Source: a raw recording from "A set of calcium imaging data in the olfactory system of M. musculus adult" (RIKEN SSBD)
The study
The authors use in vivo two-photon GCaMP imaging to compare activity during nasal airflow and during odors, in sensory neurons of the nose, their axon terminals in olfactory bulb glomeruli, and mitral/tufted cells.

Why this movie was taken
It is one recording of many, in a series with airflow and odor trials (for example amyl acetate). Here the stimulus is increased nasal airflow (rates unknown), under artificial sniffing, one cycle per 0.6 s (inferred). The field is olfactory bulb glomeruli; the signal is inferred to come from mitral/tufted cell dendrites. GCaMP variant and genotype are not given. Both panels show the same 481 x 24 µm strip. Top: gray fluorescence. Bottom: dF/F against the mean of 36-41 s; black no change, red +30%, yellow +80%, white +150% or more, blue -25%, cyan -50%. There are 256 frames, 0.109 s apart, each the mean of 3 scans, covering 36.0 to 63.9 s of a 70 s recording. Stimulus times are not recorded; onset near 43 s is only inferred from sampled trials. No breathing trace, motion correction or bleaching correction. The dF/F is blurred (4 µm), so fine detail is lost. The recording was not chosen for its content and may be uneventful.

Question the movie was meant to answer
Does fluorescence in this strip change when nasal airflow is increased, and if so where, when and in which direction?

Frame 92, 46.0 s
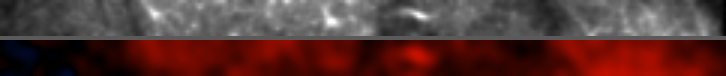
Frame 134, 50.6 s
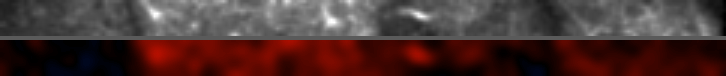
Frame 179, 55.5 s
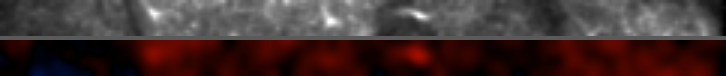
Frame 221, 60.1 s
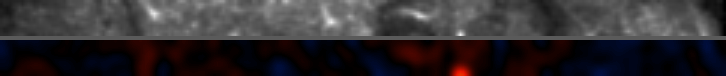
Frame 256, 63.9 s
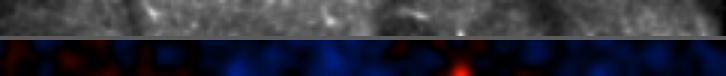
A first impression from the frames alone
One small structure switches on about 1 s after the airflow response collapses, and stays on. Seen: the spot is absent through the response, appears at about 57 s, climbs over about 2 s to above +30% and holds to 63.9 s without following the sniffs, while its neighbours are back at baseline. Inference: an OFF-type or rebound calcium rise in one juxtaglomerular cell or process released from inhibition, a long plateau potential, or slow calcium in a non-neuronal cell. A structure entering the focal plane or the strip is a serious rival, because the strip cuts the spot off. One event cannot tie its onset to the end of airflow.

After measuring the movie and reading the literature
Tiny bulb spots light up near stimulus end
In a mouse's smell centre, one tiny, faintly visible structure doubled in brightness just as the response to stronger nasal airflow was ending and stayed bright, and a different tiny structure brightened for about six seconds at nearly the same time in one odor recording, but two events cannot show whether the end of the stimulus, chance or the scanning laser caused them.

Not tested, and not testable here: whether stimulus end causes this event. There are two events in two movies, no repeated or unstimulated trials, no stimulus times and no depth reference.

During increased airflow the glomeruli in this strip brighten and follow the sniffs. A spot on the last scan row stays within about 9% of baseline while a nearby dendrite-like process rises about 60%. The glomerular signal starts to fall at 55.3-55.5 s; the spot starts at 56.7-57.2 s, reaches about +100% by 59 s and stays there to the end. The observation is confirmed, with three corrections: the spot starts during the collapse, its rise is about double, and independence from sniffing is shown only for modulation of about 8% or more, while the glomeruli modulate by 3-4%.

It does not look like sideways movement. The structure is faintly visible at baseline in the same column, its centre stays within about a tenth of a pixel, and its width (4 um or less) is constant. Slow lateral drift was already present before onset. With drift regressed out, the spot stands about 50 SD above the residual elsewhere. Depth drift is less secure: landmarks slowly lose similarity to baseline in both movies, though with no clear step at onset.

In the odor movie the airflow spot is silent (0 of 1 repeats). Another small process, about 165 um away and also on the last rows, rises at 55.9 s, dips, rises to +93% and is back by about 62.5 s. It is that movie's only local event at every threshold tried. This reversing course resembles calcium rather than drift. It begins with a small glomerular step that may be odor end or slight defocus.

So 2 of 2 movies contain one sparse, local brightening near stimulus end (seen). That is compatible with OFF or rebound calcium, with spontaneous calcium and, because 2 of 2 lie at the scan edge and late in the scan, with a laser effect. Averaging and smoothing could not create it, but the cropped strip and time window hide its shape and its end.

OFF responses are known: 3% of responding juxtaglomerular cells, with latency following odor duration (PMC3578271), and occasional mitral cells (PMC4219419). Airflow, a thin process and a plateau of over 5 s would be new only if the OFF reading held. The probable source paper could not be read. The event is real, its cause undecided, and interest moderate to low.

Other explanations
1. Object sliding along x or in from outside: below 10%. Centre stays within about 0.1 px of baseline, width constant, nothing nearby at baseline brighter than 0.32 against 0.85 at plateau. Entry along y across the cut edge is less well tested, because only the inner part of the spot is seen; field y shift is about 0.
2. Depth drift bringing an object into focus: about 20% for the main spot. For: landmark correlation with baseline falls slowly to about 0.965 in both movies; in the odor movie fine-detail contrast falls 3.5% and then 7.5%, a sign of slight defocus, and lateral shift during the main spot's rise correlates weakly with it (r 0.40 over a range of 0.04 px). Against: no clear landmark step at 56-57 s (0.006 or less between successive blocks in the odor movie, 0.005 in the main one); the odor spot vanishes while the defocus continues, and its correlation with shift is -0.15.
3. Laser or scan-edge effect: about 20%. For: 2 of 2 events on the last rows, 0 on the first row, both at 56-57 s. If clipped objects centred outside are allowed, both on the last rows has a chance of about 4%, chosen after the fact. Against: the odor event reverses under continued scanning.
4. Astrocyte or other non-neuronal calcium: open, since genotype is unrecorded; PMC3578271 says (citing Petzold 2008) that 10-s odor pulses raise astrocyte calcium.
5. Processing: the 3-scan averaging, smoothing, gamma, blur and fixed baseline cannot create one local rise at one time; smoothing widens it and blur dilutes it. The excerpt matters more: the 12-row strip clips the object and the 36-63.9 s window hides its end and any earlier events.
6. Sniff-driven glomerular signal: unlikely, as the spot stays near baseline while glomeruli respond, but weak sniff-following is not excluded.

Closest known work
Nearest: PMC3578271 (opened): mouse juxtaglomerular neurons; 3% of responding cells gave OFF calcium responses whose latency followed odor duration; 4 of 7 odor-inhibited neurons showed rebound firing. Same: a structure near glomeruli silent in the stimulus, rising near its end. Differs: whole cells, dye, odor, transient, tested with several durations. Left as new, only if the OFF reading holds: airflow as stimulus, a structure 4 um or less wide, a plateau of over 5 s.
PMC4219419 (opened): occasional OFF responses in mitral cells, rarely in glomerular interneurons, none in almost 1000 external tufted cell-odor pairs. Differs: odor, cells.
PMC3610170 (opened): apparent odor-offset responses in awake mice came from sniff bursts. Same: a warning about offset signals. Differs: whole glomeruli, sniff-driven.
PMC6597857 (opened): artificial inhalation; passages read show excitation and suppression, no sustained offset event.
PMC13116878 (opened): airflow drives basal glomerular activity; passages read do not describe offset events.
PMC11452489 (not opened, opening seen): plateau depolarizations in cultured neurons give large calcium signals; a possible mechanism only.

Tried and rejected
Lateral motion: too small and begins before onset. Focus step at 56 s: no clear landmark step, but slow slight defocus is present. Spread along rows: row onsets 56.6-57.1 s overlap within error. Sniff locking: null result, powered only for modulation of about 8% or more. Same-place repeat: none. Survey for similar events: one non-stimulus-locked event per movie at thresholds of 0.08 and above; only the first 8 of 13 main-movie events at 0.06 were listed, so smaller ones are not ruled out there. The odor-spot ramp fit was degenerate, so a threshold onset was used. The 64-70 s tail and tissue outside the strip are not available.

